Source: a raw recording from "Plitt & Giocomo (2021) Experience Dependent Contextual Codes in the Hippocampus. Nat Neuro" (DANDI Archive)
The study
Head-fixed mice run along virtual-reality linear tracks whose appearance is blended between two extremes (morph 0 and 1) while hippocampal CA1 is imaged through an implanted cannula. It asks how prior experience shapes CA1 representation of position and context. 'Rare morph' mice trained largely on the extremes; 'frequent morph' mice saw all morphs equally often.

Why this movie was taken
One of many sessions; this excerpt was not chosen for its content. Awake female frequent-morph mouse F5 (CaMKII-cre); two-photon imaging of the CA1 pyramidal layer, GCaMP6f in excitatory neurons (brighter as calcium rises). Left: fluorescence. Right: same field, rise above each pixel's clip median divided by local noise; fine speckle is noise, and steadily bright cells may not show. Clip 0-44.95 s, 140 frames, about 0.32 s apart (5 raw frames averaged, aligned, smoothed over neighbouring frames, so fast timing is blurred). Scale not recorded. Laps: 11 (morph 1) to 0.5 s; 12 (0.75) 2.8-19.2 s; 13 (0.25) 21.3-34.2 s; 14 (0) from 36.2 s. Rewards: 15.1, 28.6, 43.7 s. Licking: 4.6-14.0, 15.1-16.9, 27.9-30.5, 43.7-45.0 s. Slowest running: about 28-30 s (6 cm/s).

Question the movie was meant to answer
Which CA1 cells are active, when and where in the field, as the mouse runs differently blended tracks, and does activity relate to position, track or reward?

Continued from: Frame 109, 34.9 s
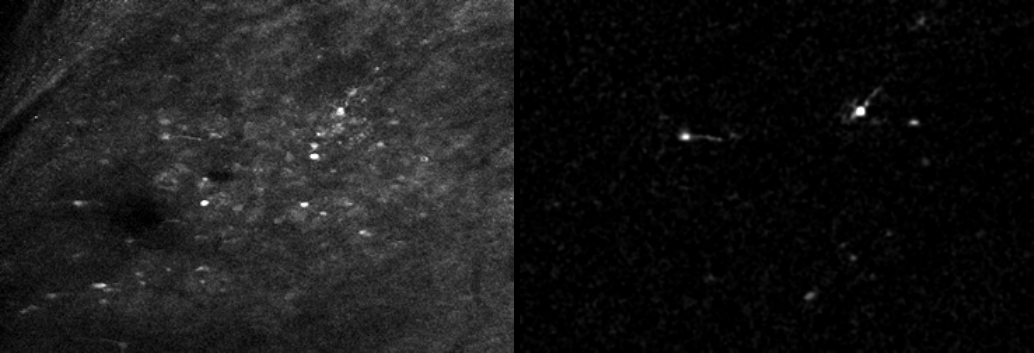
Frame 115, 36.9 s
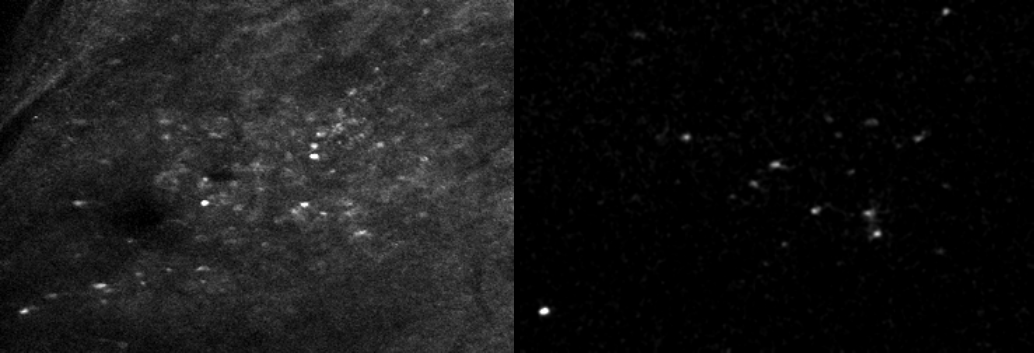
CA1 again turns over its active set between laps, and several cells are already firing when lap 14 (morph 0) starts at 36.2 s. The neuron above the central pair loses its dendritic signal by 35.6 s and its soma by about 36.2 s. The left-hand neuron's process also fades, while its soma stays raised to 36.9 s.

A cell just below the small dark gap, with a short process, peaks at 35.6-35.9 s and fades as the lap starts. It is not the dark-gap cell of the two earlier gaps; that cell, and the one right of centre that also fired in both, stay silent here. Between-lap firing therefore repeats only in part.

Cells at the far lower left, right of centre, at the right and at the far upper right switch on at 35.6-35.9 s, before the track begins, so track cues probably did not start them. The lower-left cell remains intense, suggesting repeated firing. By 36.9 s a weaker central group has joined. One of them, beside the dark gap, is the cell that fired at the start of lap 12 (3.2-4.2 s), an early sign of a start-of-track field shared by morphs 0.75 and 0.

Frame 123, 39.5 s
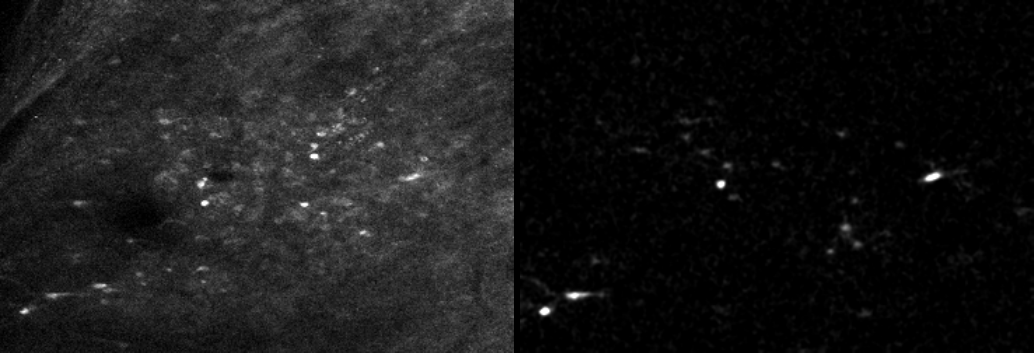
CA1 runs through a brief early lap 14 group, then narrows to a few strongly active neurons. The central cells and a right-hand pair with processes peak together at 37.2-37.5 s and mostly fade by 38.2 s. Among them, the cell with a short process beside the dark gap that opened lap 12 now peaks within about 15 cm of its earlier position, supporting a start-of-track field on morphs 0.75 and 0; it was silent on morph 0.25. A different cell beside the gap, faint at 37.2 s, is intense from 37.8 to 38.5 s and then weakens slowly, consistent with a strong burst or repeated firing followed by GCaMP6f decay. A cell lower right of centre takes a shorter turn, peaking at 38.5 s.

The far lower-left neuron dims by 37.8 s and re-brightens from 38.5 s, so it fires again rather than merely decaying. By 39.5 s its close neighbour is bright along processes on both sides; this is not the lower-left cell of lap 12.

An elongated right-hand cell has also joined. It fired at 7.1 s in lap 12, again within about 10 cm of the present position. Since there is no licking now, position explains both matches better than licking does, though each morph has one lap here.

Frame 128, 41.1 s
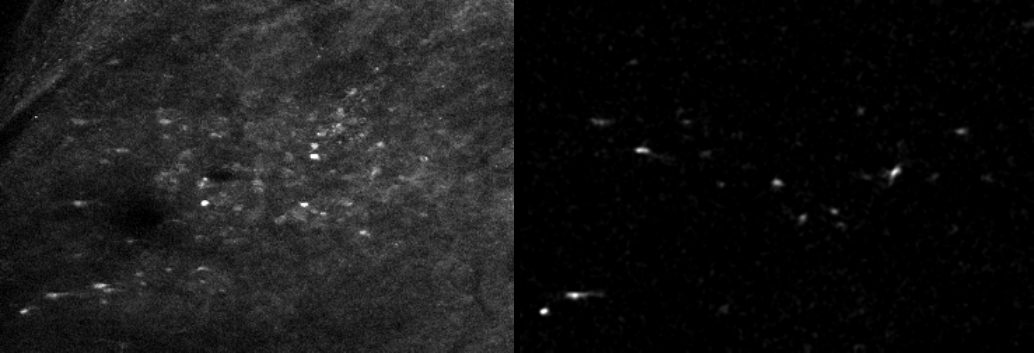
CA1 passes through a thinner stretch about 4 s into lap 14, then recruits another scattered set while two lower-left neurons keep firing. The elongated right-hand cell fades by about 40.7 s, as does the cell beside the small dark gap, so firing in both has probably eased. The lower-left pair remains bright to 41.1 s although the fine branches nearby fade by about 40.4 s. That is long for GCaMP6f decay alone, so repeated but weaker firing is likely. The mouse is running at about 45-48 cm/s, so slow passage through a field cannot explain it; broad fields or firing not tied to position could.

The neuron above the central pair that fired just after lap 13 takes a brief turn at 40.4-40.7 s, now in mid-track. A left-hand cell with a short process then strengthens, cells right of centre appear, and by 41.1 s a right-hand neuron, faint at 40.7 s, dominates with short processes.

All this precedes licking and reward (43.7 s), so neither is needed for the handover. Position or running could drive it, but this is the only morph 0 lap here.

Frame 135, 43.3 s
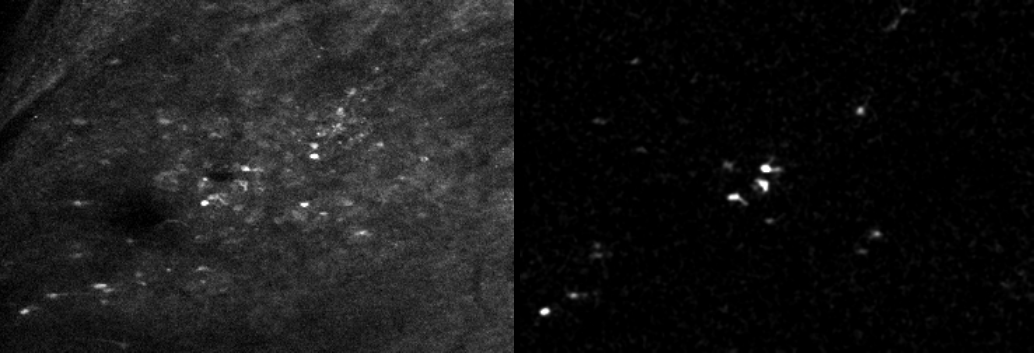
CA1 finishes one scattered set and recruits a tight group beside the small dark gap shortly before reward. The right-hand neuron and the cell right of centre peak at about 41.4 s and are faint by 42.0-42.4 s, so their firing has probably eased. A cell just above the bright central pair peaks at 41.7-42.0 s and is gone by 42.7 s, consistent with a brief burst or narrow field.

By 42.7 s the neuron below the dark gap that fired at 35.6 s is intense along its bent process, probably a dendrite, and the neuron above the central pair has joined it again. Two neighbours of the dark-gap neuron follow, the upper one clear at 43.0 s and the lower one only faint then; both are intense by 43.3 s while the first eases. Their different time courses suggest separate firing, so close neighbours can be recruited almost together despite the mostly scattered pattern so far.

The upper neighbour also rose weakly around lap 13's reward (28.8 s), at nearly the same position (about 300-310 cm), so approach position or nearness to reward could drive it.

The far lower-left neuron stays bright while its partner dims, so their activity now separates. The group begins about a second before reward and licking (43.7 s), favouring approach position or slowing over reward delivery.

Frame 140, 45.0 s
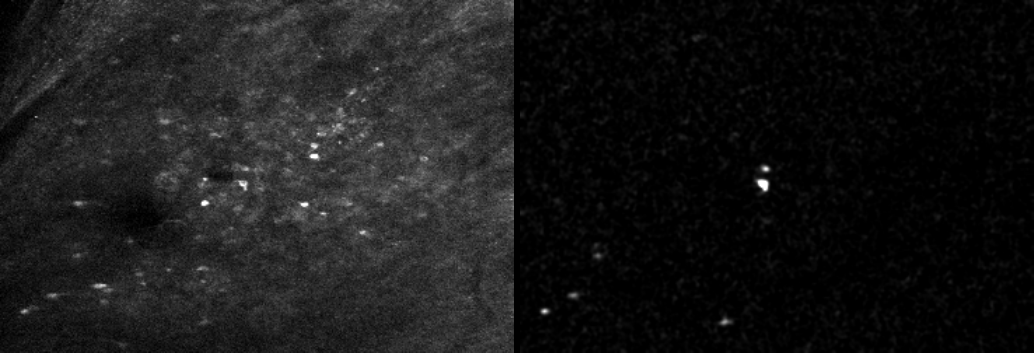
CA1 quiets for a third time around reward, though less completely, as two neighbours beside the small dark gap stay active. The upper-right and right-hand cells are already fading at reward and lick onset (43.7 s) and are nearly gone by 44.0 s, so their firing probably eased beforehand. The neuron with the bent process is gone by 44.3 s. The upper neighbour loses its process by 44.3 s while its soma dims slowly, consistent with eased firing and GCaMP6f decay. The lower neighbour stays intense to 45.0 s, so it probably keeps firing; a reward-site field or slow running within its field could explain this. It did not fire clearly at either earlier reward, whereas the upper one rose weakly at the second.

The far lower-left neuron finally weakens. A cell low in the layer appears at 44.3 s and stays weakly raised, the only clear newcomer after reward.

A fall in activity across three morphs favours a shared reward-period state over track-specific coding; the mouse slowed each time, so the two cannot be separated here. The clip ends before any recovery, and one lap per morph cannot establish remapping.

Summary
CA1 pyramidal neurons combine CA3 and entorhinal input, so in a running mouse small, changing sets of cells can represent successive positions. GCaMP6f reports their spike bursts as slowly fading calcium.

Throughout the clip, CA1 passed activity between sparse, mostly scattered cells, typically over one to a few seconds. Turnover continued between laps (0.5-2.8, 19.2-21.3, 34.2-36.2 s), so it did not depend on being on the track; two cells fired in both of the first two gaps, but not the third. Strong activity often reached dendrites: on both sides of a lower-left neuron at 6.5 s, around a right-hand neuron at 22.6 s, and along processes of two neurons at 34.9 s. Activity fell after each reward (15.1, 28.6, 43.7 s), leaving few raised cells by 16.8, 29.4-30.1 and 44-45 s. It recovered after the first two, around the end of licking; the clip ends before a third recovery. It also thinned without reward or slowing at 24.9 s, so quiet periods have more than one cause.

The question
Partly. The movie shows well which cells were active, when and where: mostly scattered, with occasional neighbours recruited together (22.6, 43.3 s).

For reward, the evidence is moderate. Activity dropped after all three deliveries without a general surge. The mouse slowed around each, but activity followed speed only weakly over the clip. In other sessions of the study, including one from this mouse, it also usually fell within about 1-3 s of reward. The intense cell beside the small dark gap at 45.0 s is an exception.

For position, the evidence is suggestive. Several cells fired at similar places on different laps: a dark-gap cell near the start (3.6 and 37.5 s), an elongated right-hand cell at about 150 cm (7.1 and 39.8 s), another at about 340 cm (13.9 and 31.7 s) and one near the track end (0.0 and 33.6 s). Of 18 repeats of a cell between laps, 8 fell within about 30 cm, against about 2 expected by chance. Other cells fired at two distant places. Turnover during steady licking (4.6-14.0 s) makes licking alone an insufficient explanation.

For track, early-lap sets overlapped only in part. One start cell fired on morphs 0.75 and 0 but not 0.25; two others on 0.75 and 0.25 but not 0. This could be partial remapping, speed or unreliable firing. With one lap per morph, the movie cannot decide.

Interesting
1. Calcium faded from dendrites before somata in most neurons measured (for example after 9.1, 22.6 and 33.0 s), falling to half in about 0.3-1.3 s in dendrites and 0.5-2.3 s in somata. The order holds after scaling each signal to its own peak, so noise alone does not explain it. Faster clearance in thin processes after invasion by back-propagating spikes could, but so could spikes reaching dendrites less well late in a burst. Faster unsmoothed imaging with spike recording would separate these.

2. A far lower-left neuron stayed active, with dips, from about 35.6 s until it weakened near 45 s, spanning gap, track and reward approach. It was only weakly raised in lap 12 (strongest at 11.3 s) and silent through lap 13. Broad tuning on morph 0, a slow excitability change or sensor overload are possible. Persistence is clear; cause is uncertain. Many laps, with spike recording from this cell, would separate them.

3. Neighbours beside the small dark gap were recruited almost together near reward (43.3 s), and one outlasted the fall in activity. The other had risen weakly at nearly the same position and reward phase in lap 13 (28.8 s). They could share input or reward-approach tuning; some CA1 cells shift their fields with a moved reward (PMC12229899), but a dense recording found no extra similarity between nearest neighbours (PMC12933062), so chance is likely enough. Confidence is low. Moving the reward and testing pair correlations against distance, after correcting signal contamination, would help.

